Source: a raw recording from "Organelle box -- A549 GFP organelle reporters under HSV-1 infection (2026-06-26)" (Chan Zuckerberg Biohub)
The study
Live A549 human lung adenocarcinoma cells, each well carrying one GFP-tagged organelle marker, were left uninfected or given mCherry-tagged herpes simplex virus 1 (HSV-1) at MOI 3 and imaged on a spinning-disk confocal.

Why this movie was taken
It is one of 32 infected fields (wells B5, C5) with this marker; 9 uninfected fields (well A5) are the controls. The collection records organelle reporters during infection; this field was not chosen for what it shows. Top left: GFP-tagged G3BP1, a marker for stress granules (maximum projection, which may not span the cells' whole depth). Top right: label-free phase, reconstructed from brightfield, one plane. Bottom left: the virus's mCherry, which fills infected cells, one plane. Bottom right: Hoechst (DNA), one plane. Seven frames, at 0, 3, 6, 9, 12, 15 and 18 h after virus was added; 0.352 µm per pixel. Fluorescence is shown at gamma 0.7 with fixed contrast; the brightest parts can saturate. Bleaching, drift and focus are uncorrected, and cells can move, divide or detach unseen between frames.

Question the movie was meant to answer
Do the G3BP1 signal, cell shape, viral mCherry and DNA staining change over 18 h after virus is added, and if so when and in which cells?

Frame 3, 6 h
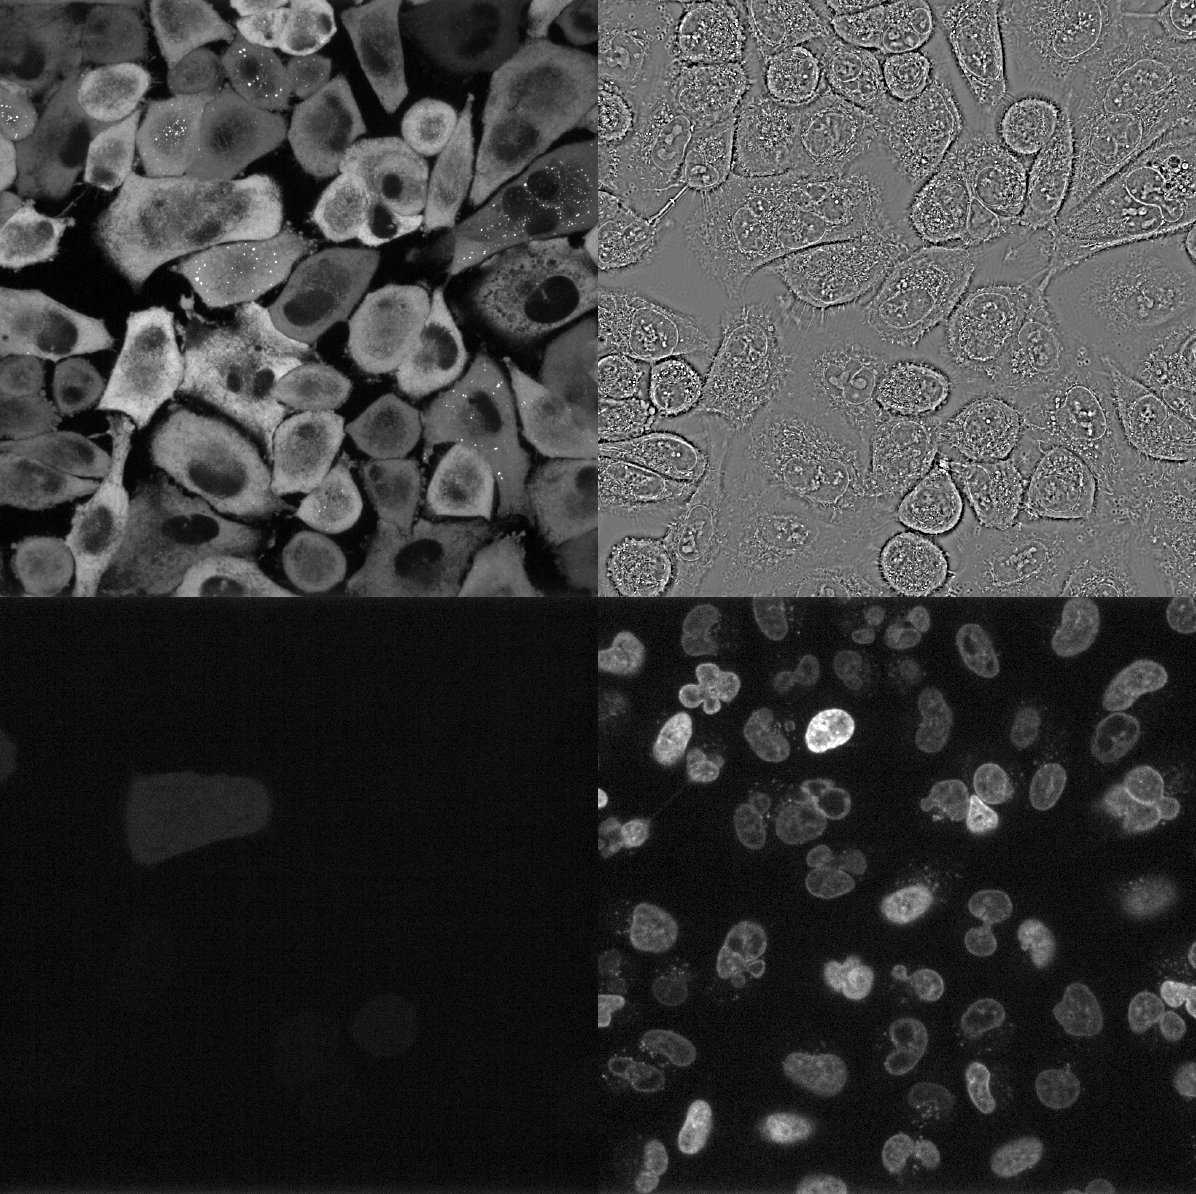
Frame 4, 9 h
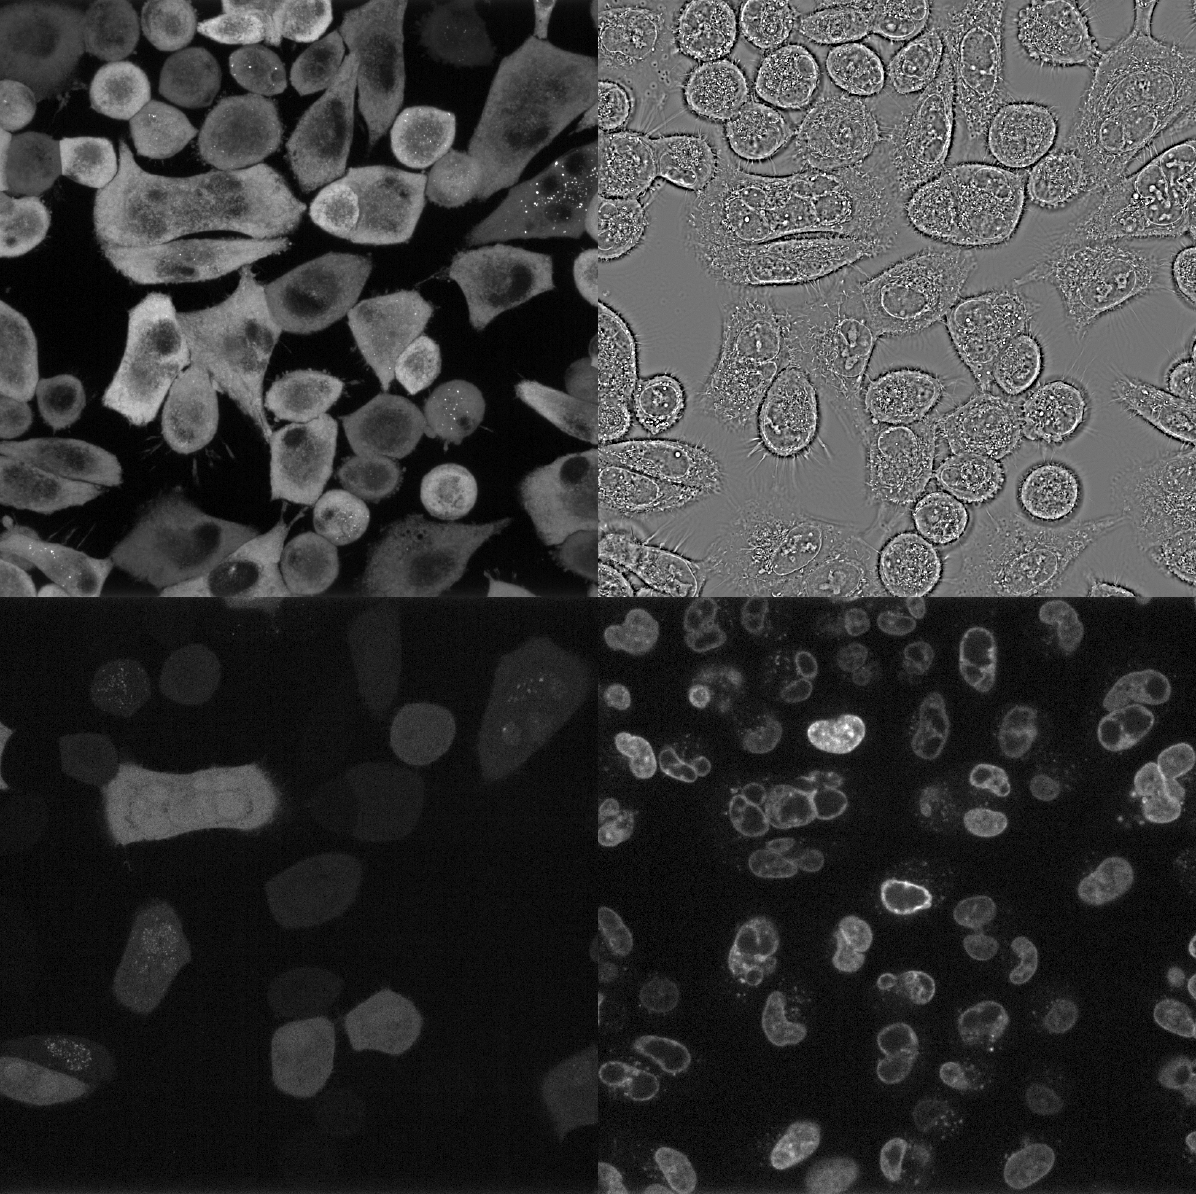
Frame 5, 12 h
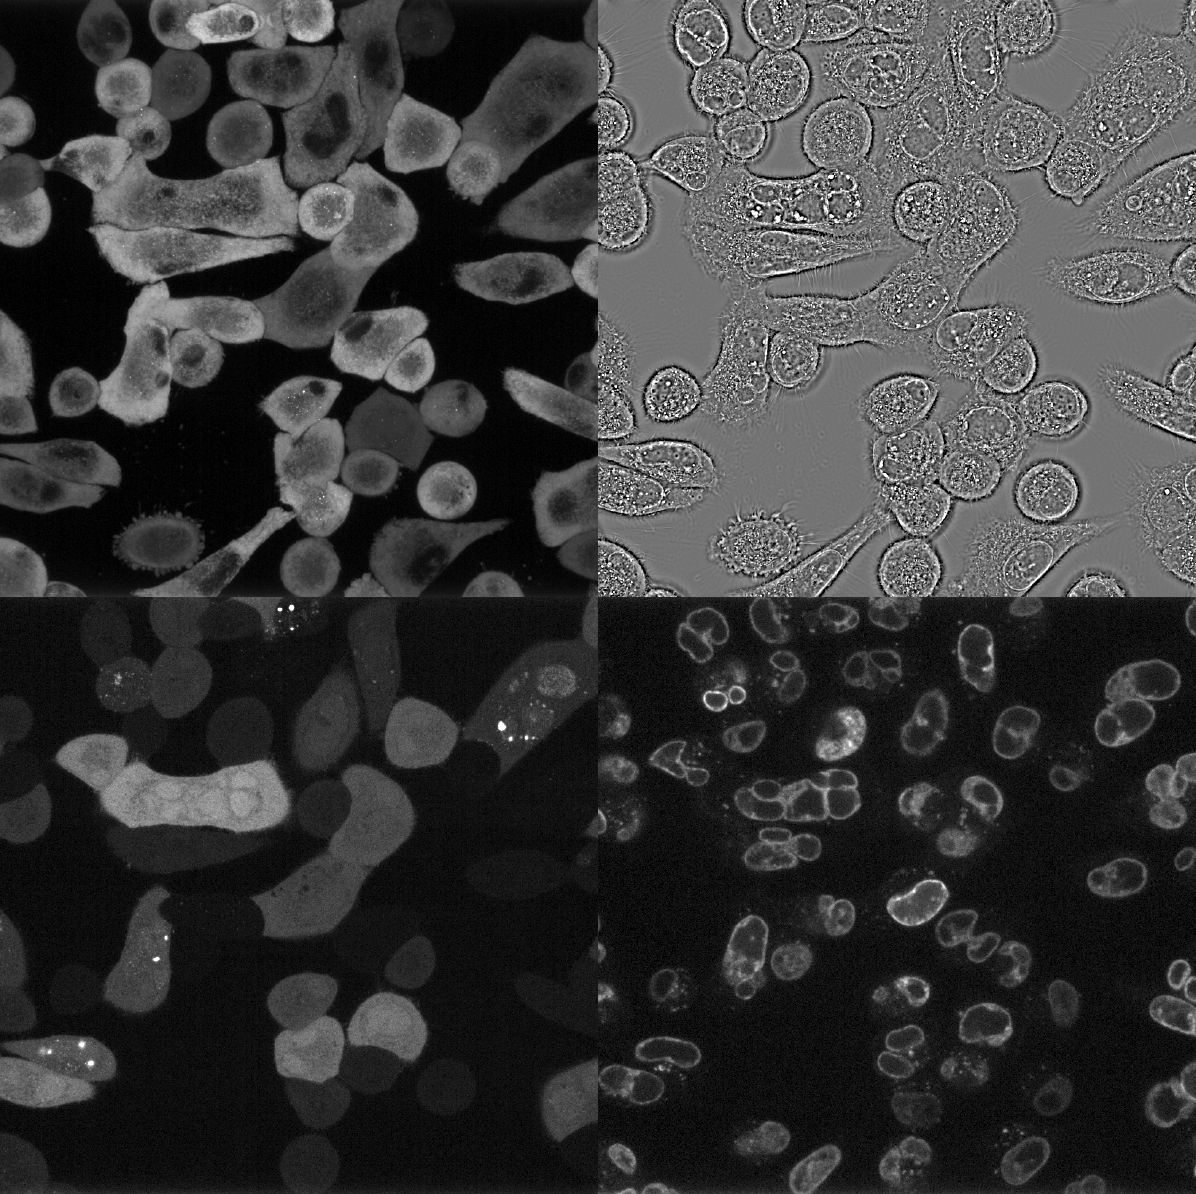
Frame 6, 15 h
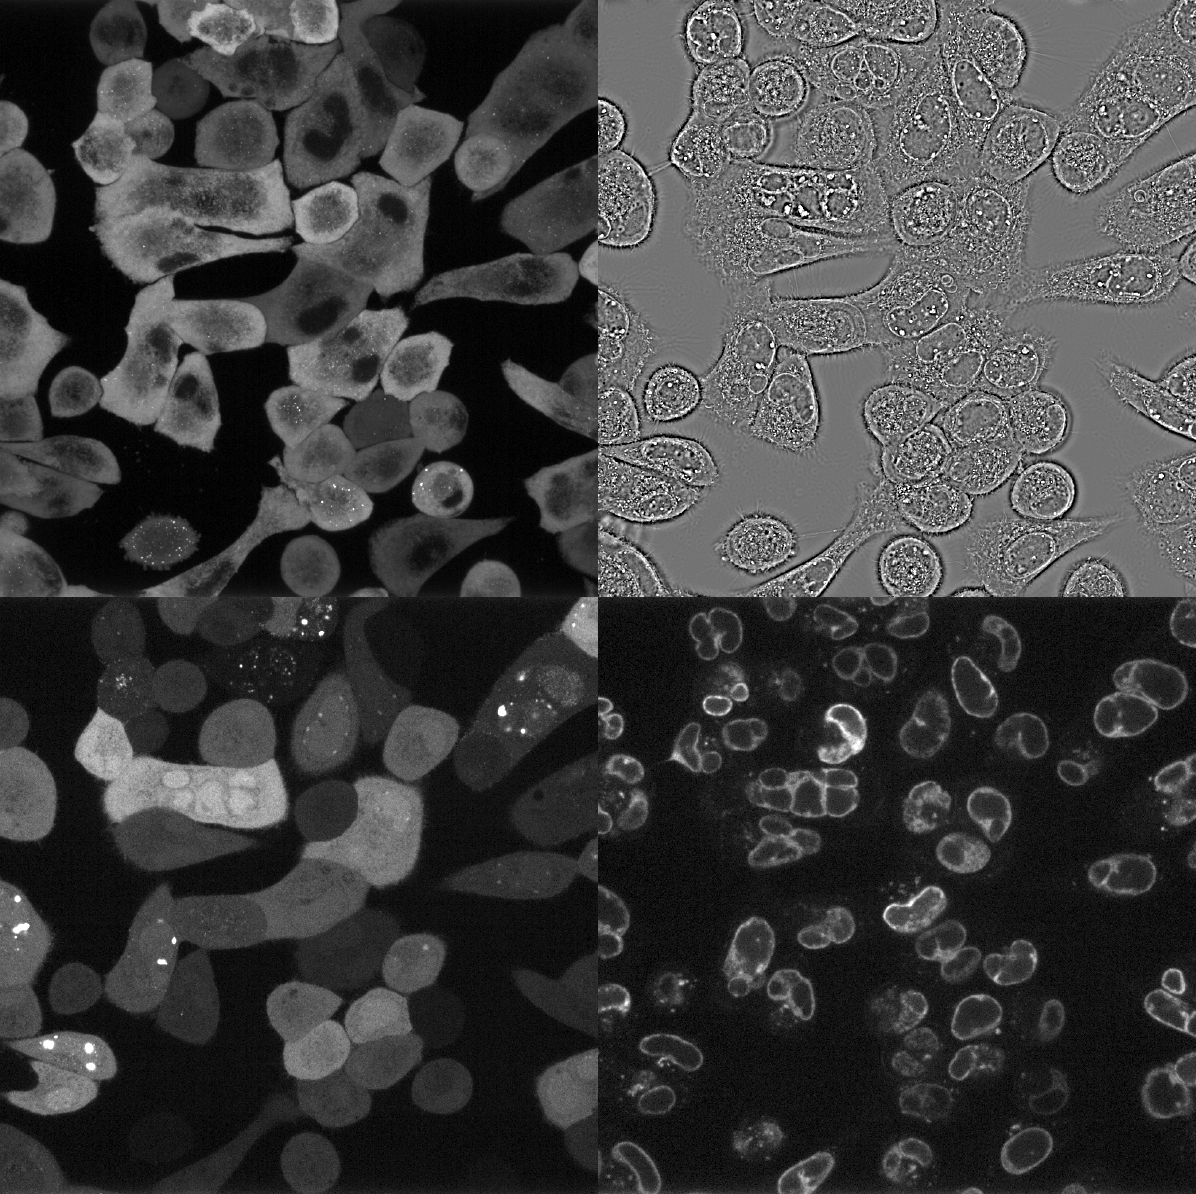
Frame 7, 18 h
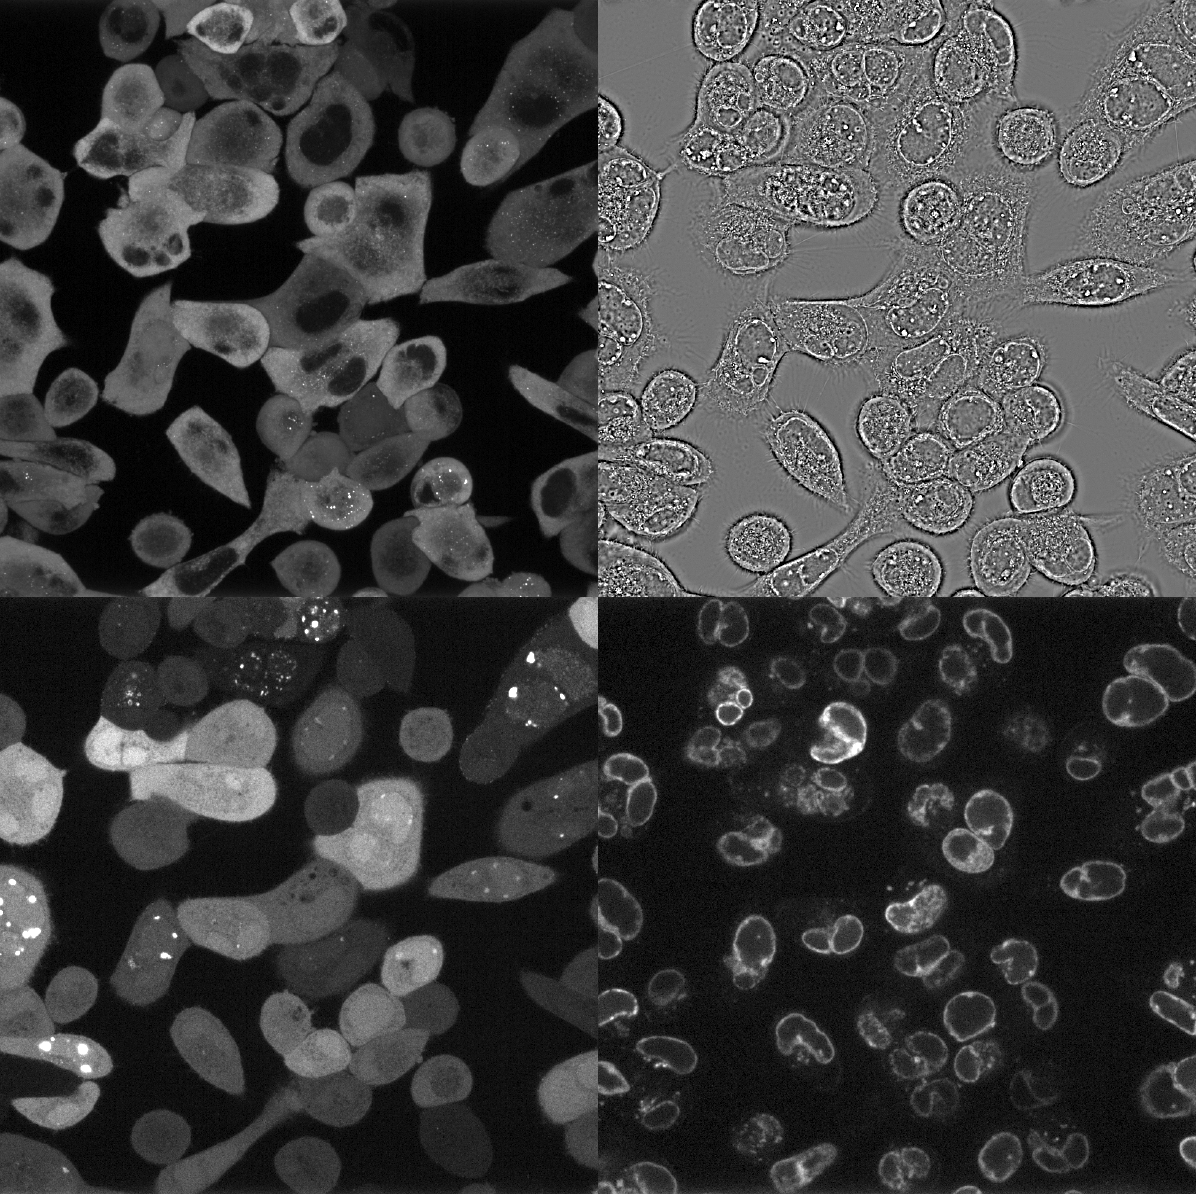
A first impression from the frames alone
One cell makes G3BP1 granules, clears them, then makes finer ones while mCherry is still rising. Frames: bright discrete puncta at 6-9 h are gone at 12 h, and many fine, dimmer specks are present at 18 h in the same cell with clear and rising mCherry. Inference: G3BP1 condensation is re-entrant during infection, and the two waves may be different bodies with different triggers, such as early RNA sensing and late dsRNA or host mRNA decay. A simple model in which viral suppression is switched on once and stays on does not predict this. Sampling every 3 h may hide faster cycling.

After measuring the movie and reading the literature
Stress-granule marker clumps, clears, then faintly re-clumps in one cell
In one herpes-infected lung cell, bright dots of the stress-granule protein G3BP1 appear before the viral red signal is clear, are almost gone at 12 h when that signal starts, and return as fainter dots by 18 h while it is still rising; the full sequence was seen clearly in this one cell only.

Tests the claim needs but that cannot be run here come first: a second granule marker or poly(A) RNA stain (one or two kinds of body), full z-stacks at 12 h (true clearing), and minutes-scale sampling (one gap or many). None is in these files.

What is seen, in one cell: a multinucleate cell cut by the right edge makes bright G3BP1 granules at 6 and 9 h, has almost none at 12 h, and shows dimmer specks at 18 h. Its cluster of nuclei is followed in Hoechst from 3 to 18 h, so it is one cell. Very strong spots number 18, 19, 0, 0 and 1 at 6, 9, 12, 15 and 18 h; at a lower threshold 28, 22, 1, 1 and 8, the 9 h value being inflated by nuclear edges. Cytoplasmic GFP stays nearly constant, so reporter loss does not explain the gap. mCherry is barely above background at 9 h, slightly at 12 h, and clear at 15 and 18 h. The late dots are dimmer but not measurably finer.

Evidence against: two dim uninfected cells have as many moderate spots per area as the target at 18 h; only the excess of bright over dark peaks at the lowest threshold (20 against 1) separates it. The whole main field has its fewest bright spots and least GFP detail at 12 h, so the maximum projection or focus could have exaggerated the gap. Puncta remaining in other cells of that frame, and a C5_12 cell that also clears at 12 h while its field count holds, argue against this as the full cause.

The full sequence was clear in 0 of 3 other infected movies, with one weak candidate in C5_12. Loss of granules coincided with mCherry onset in 2 of 5 followed cells. One cell cleared while mCherry was barely detectable, one B5_13 cell cleared without clear mCherry, and one accumulated granules while strongly mCherry-positive. Viral clearance at reporter onset is therefore not established. Whole-field counts did not separate infected from control fields.

The first reader's observation largely holds; re-entry is supported for this cell at 3 h sampling, while two bodies with different triggers is untested. A simple one-way suppression switch is also unneeded: oscillating virus-induced stress granules are already described, HSV antagonists of granule formation are known, late HSV-1 granules are counted in HT1080 cells, and small RNase L bodies occur in A549. What remains new is a single HSV-1-infected cell's sequence timed against a viral reporter, not found in nine searches, with key oscillation papers unopenable. I rate it a new case of a known kind.

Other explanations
(a) Projection or focus at 12 h: about 0.2. For: the main field as a whole has its fewest bright isolated spots at 12 h (35, 5, 18, 29 at 9, 12, 15, 18 h) and its lowest GFP fine-detail score (0.300); the projection may not span the cell, whose visible outline changes; thicker cells dilute spots. Against: some other cells in the same frame still show puncta, the C5_12 cell also clears at 12 h although its field count hardly drops (48 to 40), the early spots were very bright, and cytoplasmic GFP is unchanged. (b) The 18 h specks are texture or non-specific: about 0.2. For: two dim control cells have similar >0.4 density. Against: 20 bright versus 1 dark peak at >0.25, controls near balance. (c) Two compositionally different bodies, e.g. stress granules then RNase L-dependent bodies: about 0.15. For: late dots dimmer; RNase L bodies are small G3BP1 foci in A549. Against/untested: width unresolved, no second marker. (d) First wave is a bystander/paracrine response: about 0.15; mCherry reports expression, not entry, so not separable. (e) Cell swap: below 0.03.

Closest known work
Nearest: PMC11234502 (opened), a review stating that virus-induced stress granules are transient and oscillate through eIF2a phosphorylation/dephosphorylation, citing Ruggieri 2012 (PMC3873964, not openable) and Klein 2022 (PMC8942376, not openable). Same: granules come, go and return. What is left: one HSV-1-infected cell with the sequence set against a viral reporter. PMC13431489 (opened): HSV-1, HT1080 GFP-G3BP1 cells, MOI 1, replication-dependent granules increased at 24 and 36 h; same: late granules; differs: population percentages, no clearing of single cells in passages read. PMC6513825 (opened): HSV-1 vhs and Us11 block PKR, HSV-2 vhs disrupts granules; no re-formation. PMC7008361 (opened): RNase L bodies in A549, RNase L shrinks existing granules; poly(I:C), not HSV-1. PMC8976915 (opened): paracrine granules in calicivirus bystanders. PMC6821131 (opened): vhs limits dsRNA; vhs-null virus triggers granules. PMC11998503 (abstract only): PRV IE180 inhibits granules through G3BP. PMC4248931 (HSV-2 vhs; not openable).

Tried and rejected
Whole-field counts did not separate infected from uninfected fields (bright isolated spots 1.2-3.4 per 1000 um2 in controls, 0.3-3.7 in infected), because texture and perinuclear specks are detected, so induction by infection rests on inspection, not on these counts. At 9 h only 0.00-0.11 of such spots lay in mCherry-positive area making up 0.18-0.41 of cell area, but the same background limits this, and at 12-18 h the spots follow mCherry area more closely; not used as proof. First spot count was dominated by edges. Summed GFP in spots was rejected because it gives 17% at 3 h where no granules are seen. Counts at 15-18 h in the second main-movie cell, the tall neighbour and partly the C5_12 cell are edge-affected (negative peaks as many). An earlier reading that the B5_13 upper-right cell turns mCherry-positive at 18 h was withdrawn: the patch belongs to its neighbour.

